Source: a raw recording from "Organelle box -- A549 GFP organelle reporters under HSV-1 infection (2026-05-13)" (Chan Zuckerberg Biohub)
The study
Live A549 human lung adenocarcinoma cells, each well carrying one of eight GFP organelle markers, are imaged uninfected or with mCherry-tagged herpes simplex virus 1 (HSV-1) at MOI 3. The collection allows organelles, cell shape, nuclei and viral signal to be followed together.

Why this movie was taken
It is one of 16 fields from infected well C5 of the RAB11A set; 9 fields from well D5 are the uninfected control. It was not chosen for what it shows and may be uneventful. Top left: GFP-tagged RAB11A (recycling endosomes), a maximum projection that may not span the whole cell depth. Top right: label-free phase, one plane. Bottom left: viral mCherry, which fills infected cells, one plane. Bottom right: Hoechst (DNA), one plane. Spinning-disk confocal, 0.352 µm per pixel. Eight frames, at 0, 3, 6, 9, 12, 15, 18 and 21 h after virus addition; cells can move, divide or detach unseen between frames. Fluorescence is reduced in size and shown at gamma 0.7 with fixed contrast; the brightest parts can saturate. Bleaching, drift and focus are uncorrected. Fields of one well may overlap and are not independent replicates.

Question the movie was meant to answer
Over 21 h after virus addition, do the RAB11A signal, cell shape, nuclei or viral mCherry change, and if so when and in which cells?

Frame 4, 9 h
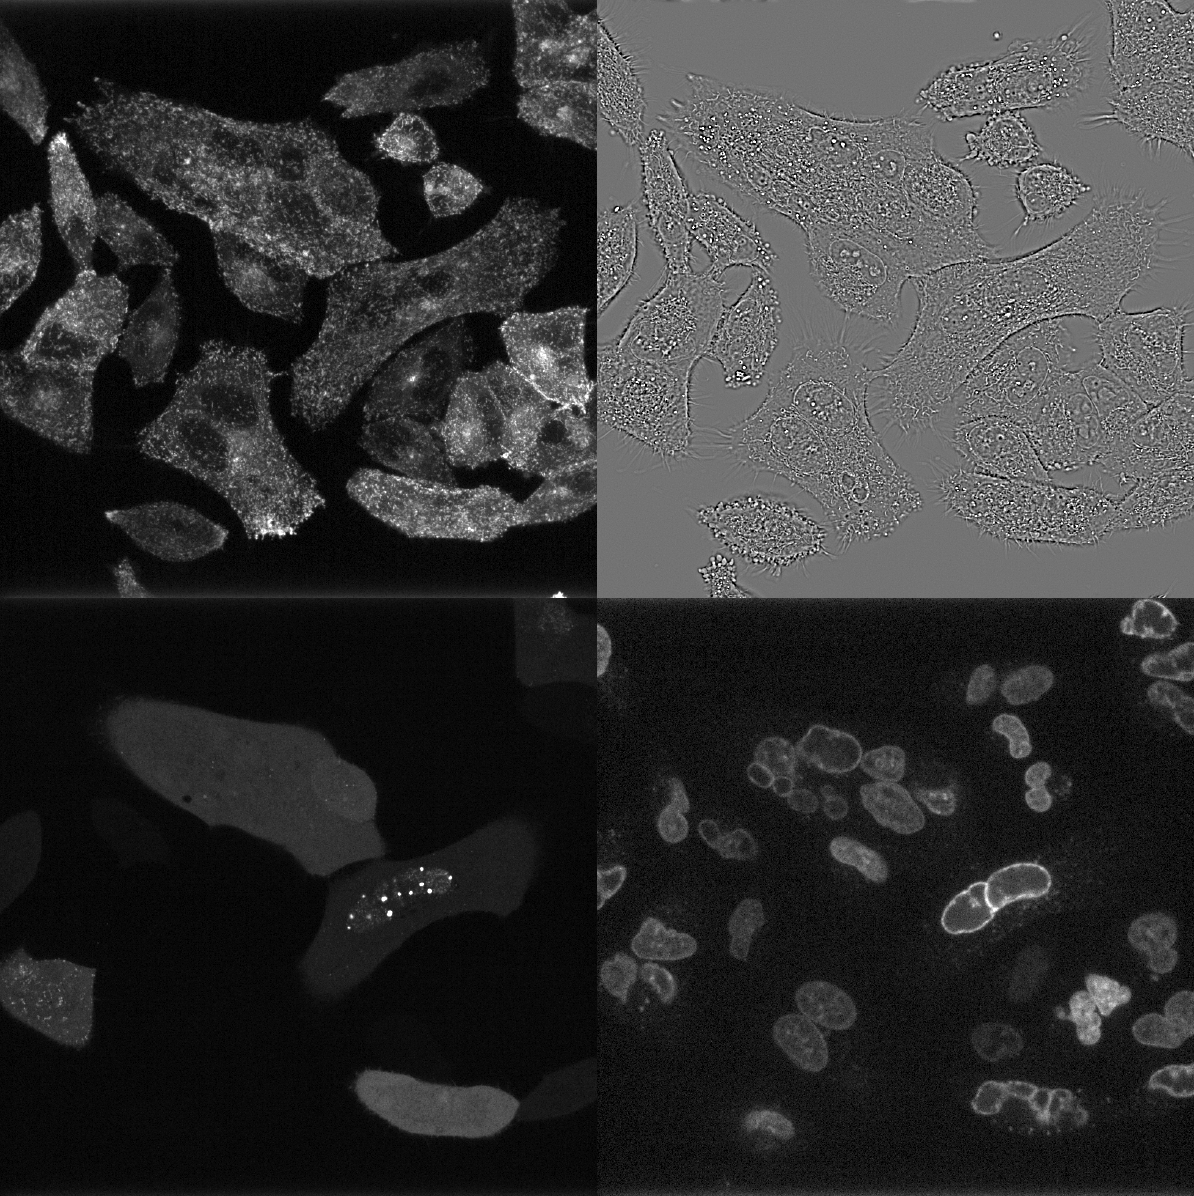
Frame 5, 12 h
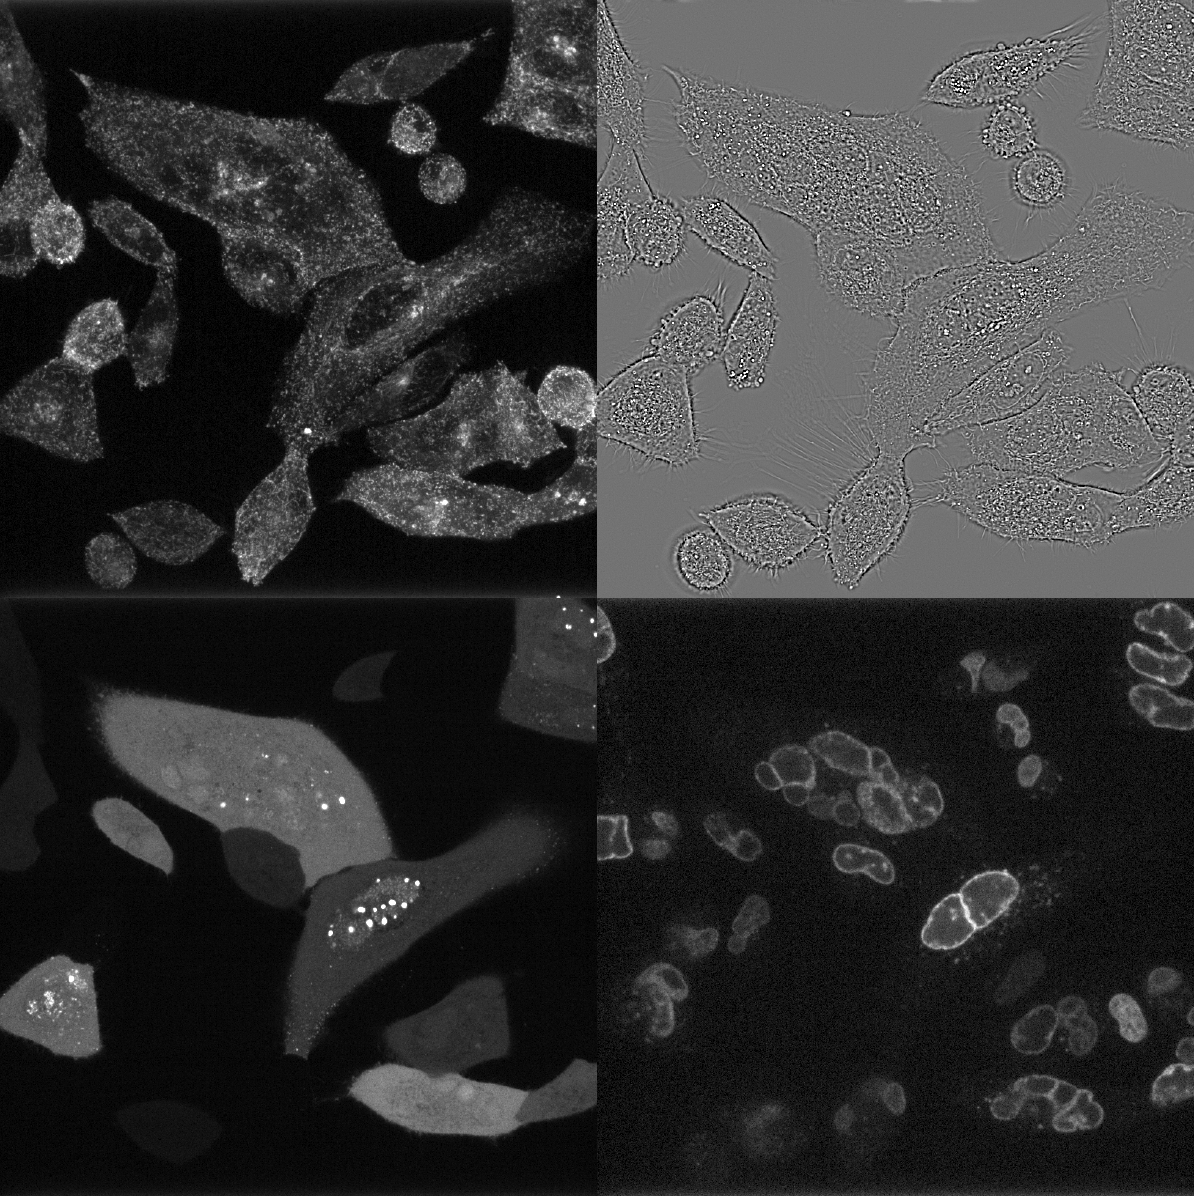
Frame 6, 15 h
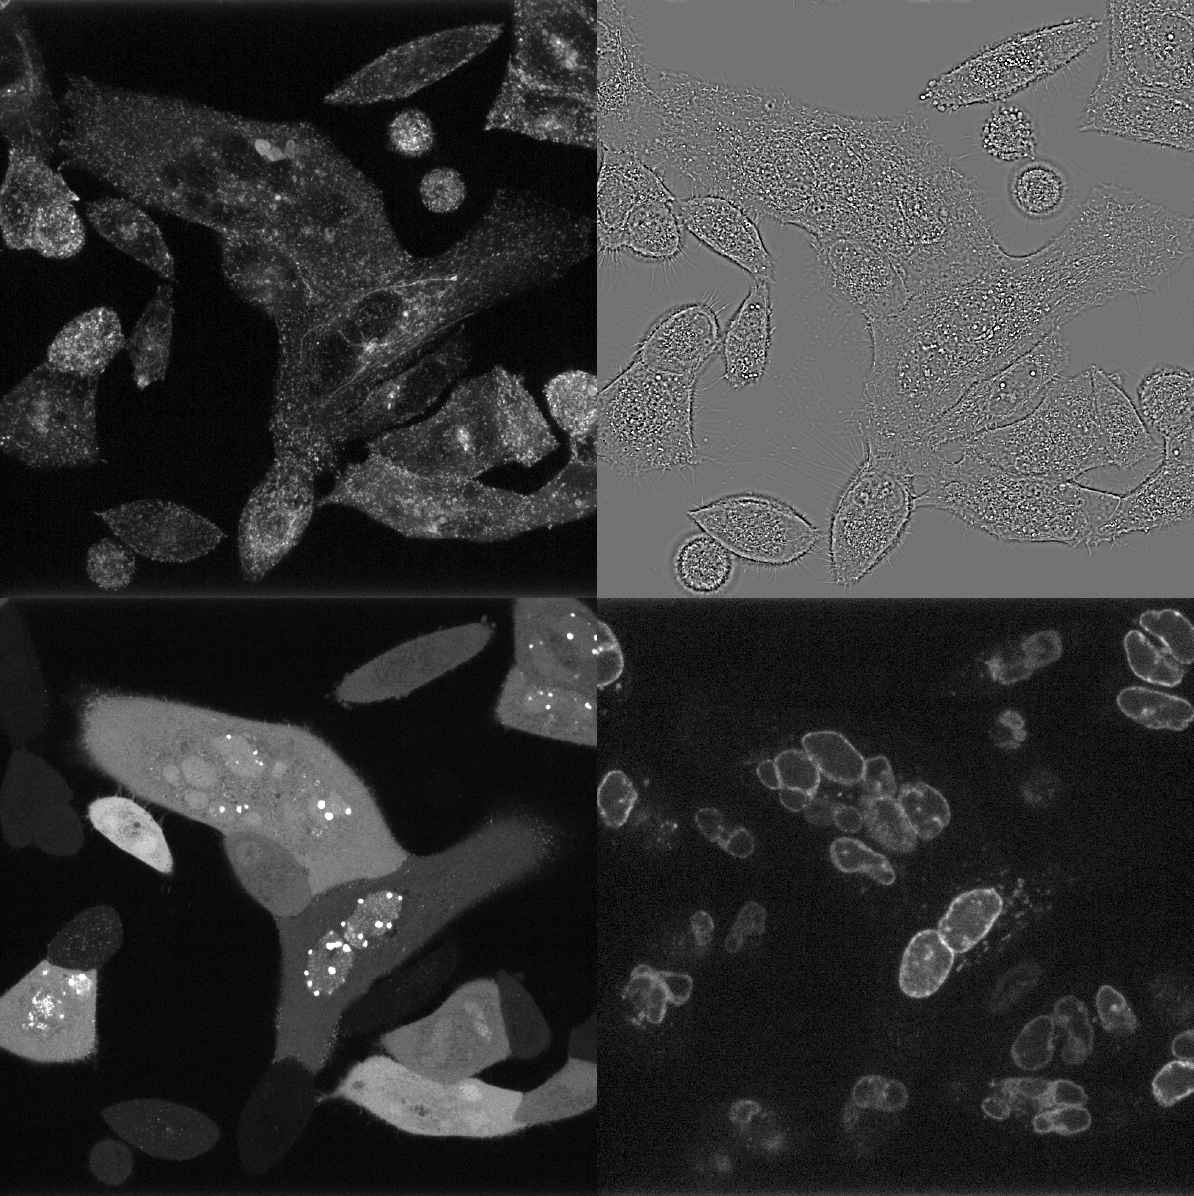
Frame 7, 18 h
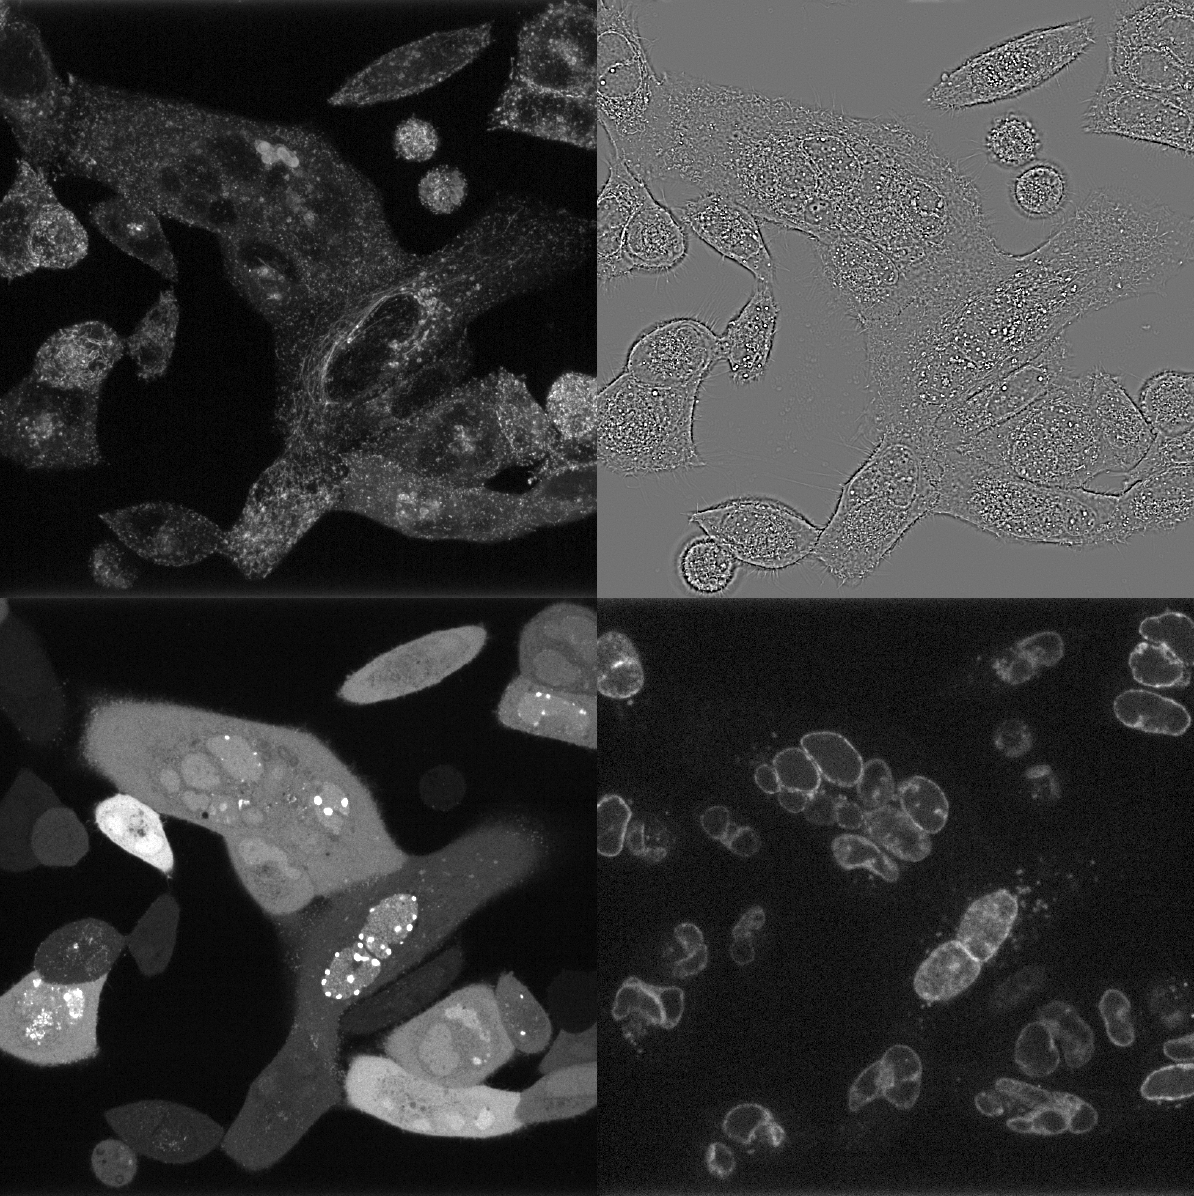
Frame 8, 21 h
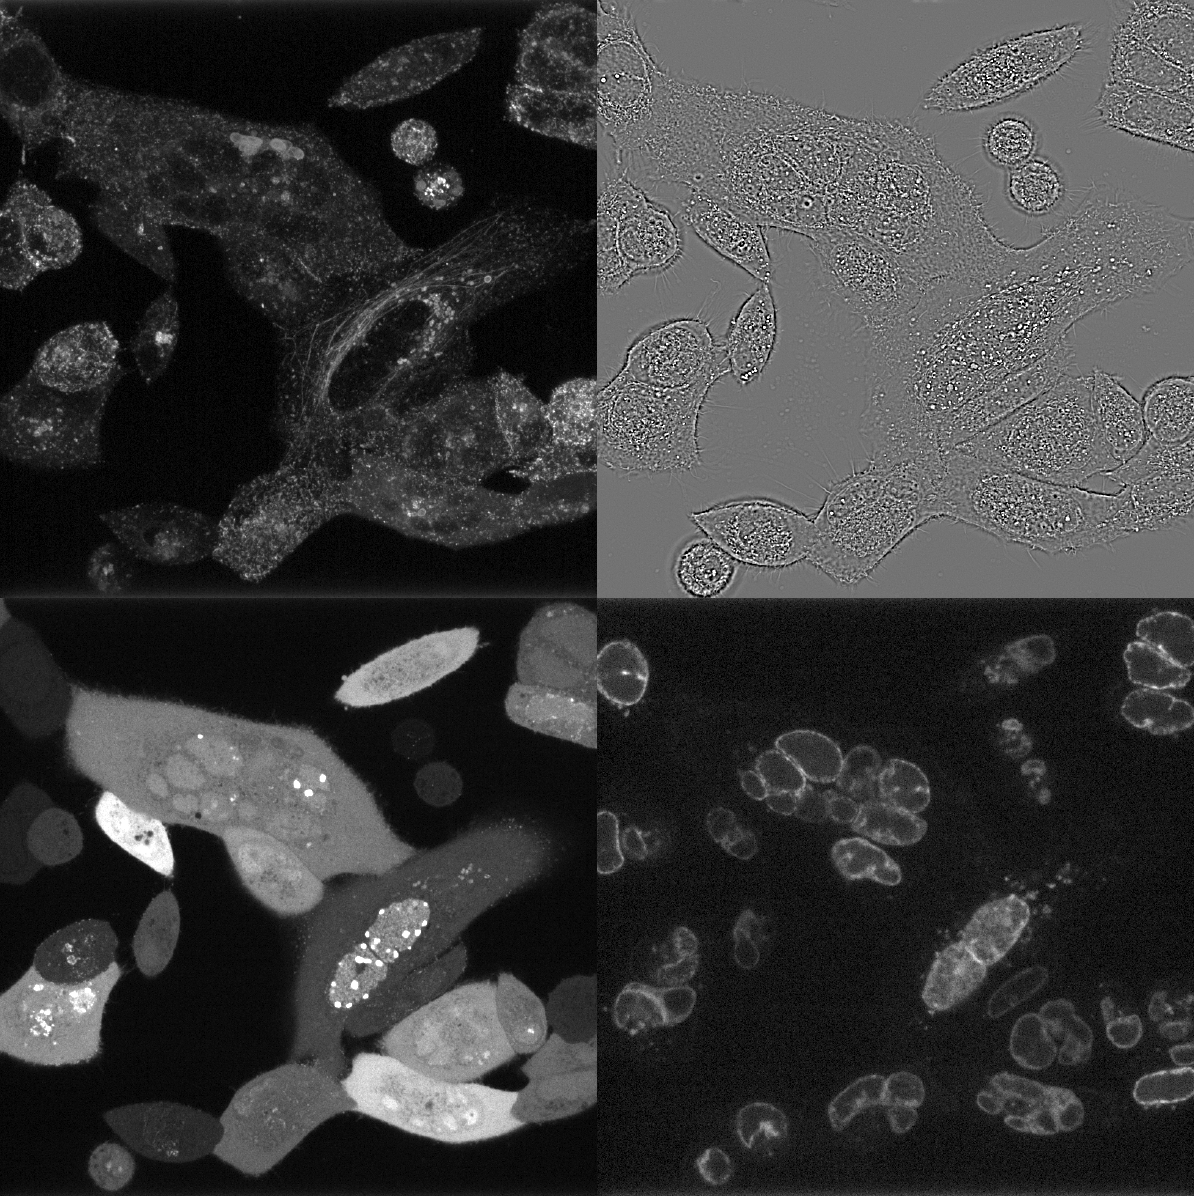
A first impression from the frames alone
Viral mCherry collects in enlarging foci along the nuclear periphery while the cytoplasm nearly stops brightening. Seen: by 9 h the two touching nuclei carry discrete mCherry foci. At 15-21 h the foci are larger, line much of each nuclear outline like beads and continue along the interface between the nuclei. The cytoplasm stays dim and changes little from 12 h, while neighbours that started later overtake it. The far bigger syncytium has many nuclei but few foci. Inference: the foci may be a sink for tagged product (capsid or tegument assemblies, or misfolded reporter) that coarsens with time, and this cell may be stalled at assembly or export. Peripheral placement would fit sites near marginated chromatin or the nuclear envelope. The tagged viral protein is not stated, so a tag artefact is a serious alternative.

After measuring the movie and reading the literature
Viral protein clumps gather at the nuclear edge
In a minority of herpes-infected lung cells the red-tagged viral protein forms bright clumps inside the nucleus, more often beside the nuclear edge than chance predicts, which most resembles the known clumping of tagged viral capsid protein.

Three things the claim needs could not be tested: which protein carries mCherry, whether the foci contain capsids, and whether export is blocked. The record names no fusion, and mCherry is a single plane. A fourth, whether foci move to the nuclear edge with time, was tested and does not generally hold.

Herpes simplex virus assembles capsids in the nucleus while pushing host chromatin against the envelope. In the large central binucleate cell, viral mCherry forms bright intranuclear bodies: 9 at 9 h averaging 1.45 um2, 17 at 15 h averaging 3.2 um2, with size then level. The brightest are clipped, so later brightening is invisible and areas may be inflated.

From 12 h about two thirds lie within 1 um of the chromatin rim, against a quarter expected; at 9 h only 2 of 9 do. A cruder first test on the outer nuclear edge was not significant. The 9 h against 12 h difference is itself weak (Fisher p 0.10). By 18-21 h most foci hold their positions.

The cytoplasm slows but still rises about 44% from 12 to 21 h, and the syncytium above is flatter at 15-21 h. Nucleoplasm outside the foci more than doubles, so production continues. Visible foci hold a fifth to a quarter of nuclear signal, a falling share, though clipping makes these lower bounds. Focus number does not predict a dim cytoplasm. The sink idea is not supported.

The foci recur. In four infected fields 22 of 96 mCherry-positive nuclear masses have at least three at 21 h. Excluding the central cell, 13 of 15 masses with at least five foci exceed chance for rim position (79 of 154 foci, 41.8 expected); field C_5_14 is weakest. The near-rim fraction there is already raised at 9 h and flat after. The one uninfected field opened has none. All infected fields are from one well and foci share nuclei, so p values are descriptive.

The best explanation, an inference, is aggregation of a tagged structural protein, most simply mCherry-VP26. Tagged VP26 makes large nuclear aggregates, varying with tag, cell type and stage, often lacking capsids. Against it, that paper found the red tag least prone to aggregate. VP26-mCherry capsids in Vero cells did not accumulate at the envelope up to 12 h, so these static bodies are unlikely to be queued free capsids.

What remains new is slight: a measured rim bias of such bodies in living A549 cells. The foci are real and repeatable, and probably already explained.

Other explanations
1. Genuine capsid assembly sites (assemblons with capsids), about 15%. For: place beside marginated chromatin, onset by 9 h, and assemblons with HSV1(F) reported from 6 h. Against: PMC3432071 found many such aggregates lack capsids. Not separable without EM; a mixture is possible.

2. Another tagged tegument or reporter protein condensing at nuclear bodies, about 12%. For: tag unknown. Against: compact 2-3 um2 rim bodies within a separately filled nucleoplasm do not look like large replication compartments.

3. Display or single-plane artefact as a full explanation, about 3%. Gamma and clipping inflate focus size. One plane can miss foci, and a focus on the upper or lower surface can look internal. Hoechst background rises a little with mCherry (p25 0.026 to 0.043; bleed-through or cell thickness). The opened control has no foci. The maximum projection applies only to GFP, so it did not produce these foci.

4. Dim cytoplasm because the cell is flat, large or a low expresser: not excluded, and needs no sink.

5. Focal or nuclear shape change explaining the apparent movement to the rim: not excluded. The Hoechst rim/interior ratio falls from about 1.8 to 1.0 between 9 and 21 h. Rim bias is already present at 12 h with a crisp rim.

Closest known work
NEAREST: PMC3432071 (opened, passages). Fluorescent VP26 in HSV-1 forms large nuclear aggregates depending on tag, cell type and stage; they resemble assemblons, which form with HSV1(F) from 6 h and are prominent at 16 h; many lack capsids. Same: nuclear aggregates of a tagged viral protein, timing, cell-to-cell variation. Differs: Vero/HeLa/RPE/neurons, fixed cells in the passages read, mRFP tag least aggregating, no rim-distance measure seen. Left as new: only a measured rim bias over time in living A549 cells. Ward 1996 (assemblons) and de Oliveira 2008, cited there, were not opened and could contain it.

PMC8673650 (opened, passages): VP26-mCherry HSV-1 with Hoechst, Vero, spinning disk. Same: chromatin marginates, then becomes more permissive. Differs: mobile single capsids, no accumulation at the envelope up to 12 h.

PMC13757682 (opened, passages): review of HSV-1 nuclear remodelling; chromatin-poor zones may favour condensate growth. No VP26 foci in the passages returned.

Not opened, abstracts only: PMC6832731, PMC5378911, PMC5473834 (chromatin margination and capsid access); PMC2913958 (VP26 mutant with aggregated nuclear capsids).

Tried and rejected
Sink dimming the cytoplasm: no relation across 97 nuclear masses. Arrest of the cell: nucleoplasm keeps rising. Docking over time as a general behaviour: run outside the central cell at two thresholds; near-rim fractions 0.47 to 0.57 (threshold 0.12) and 0.43 to 0.58 (threshold 0.07), with no lasting rise. First rim test from the blurred outer edge: not significant at any time; it was redone from the Hoechst rim peak with size-matched placement, so that significance depends on a better edge definition chosen after the first test. Hoechst excess at foci (0.33 against 0.27 at matched depth): not interpreted; rim position or bleed can give it. Tracking at 9-15 h: no better than jitter. RAB11A tubules round these nuclei at 15-21 h: conspicuous only in this cell by eye, outside the claim. The control passed the mCherry threshold for one edge object at 9, 12 and 21 h, without foci.

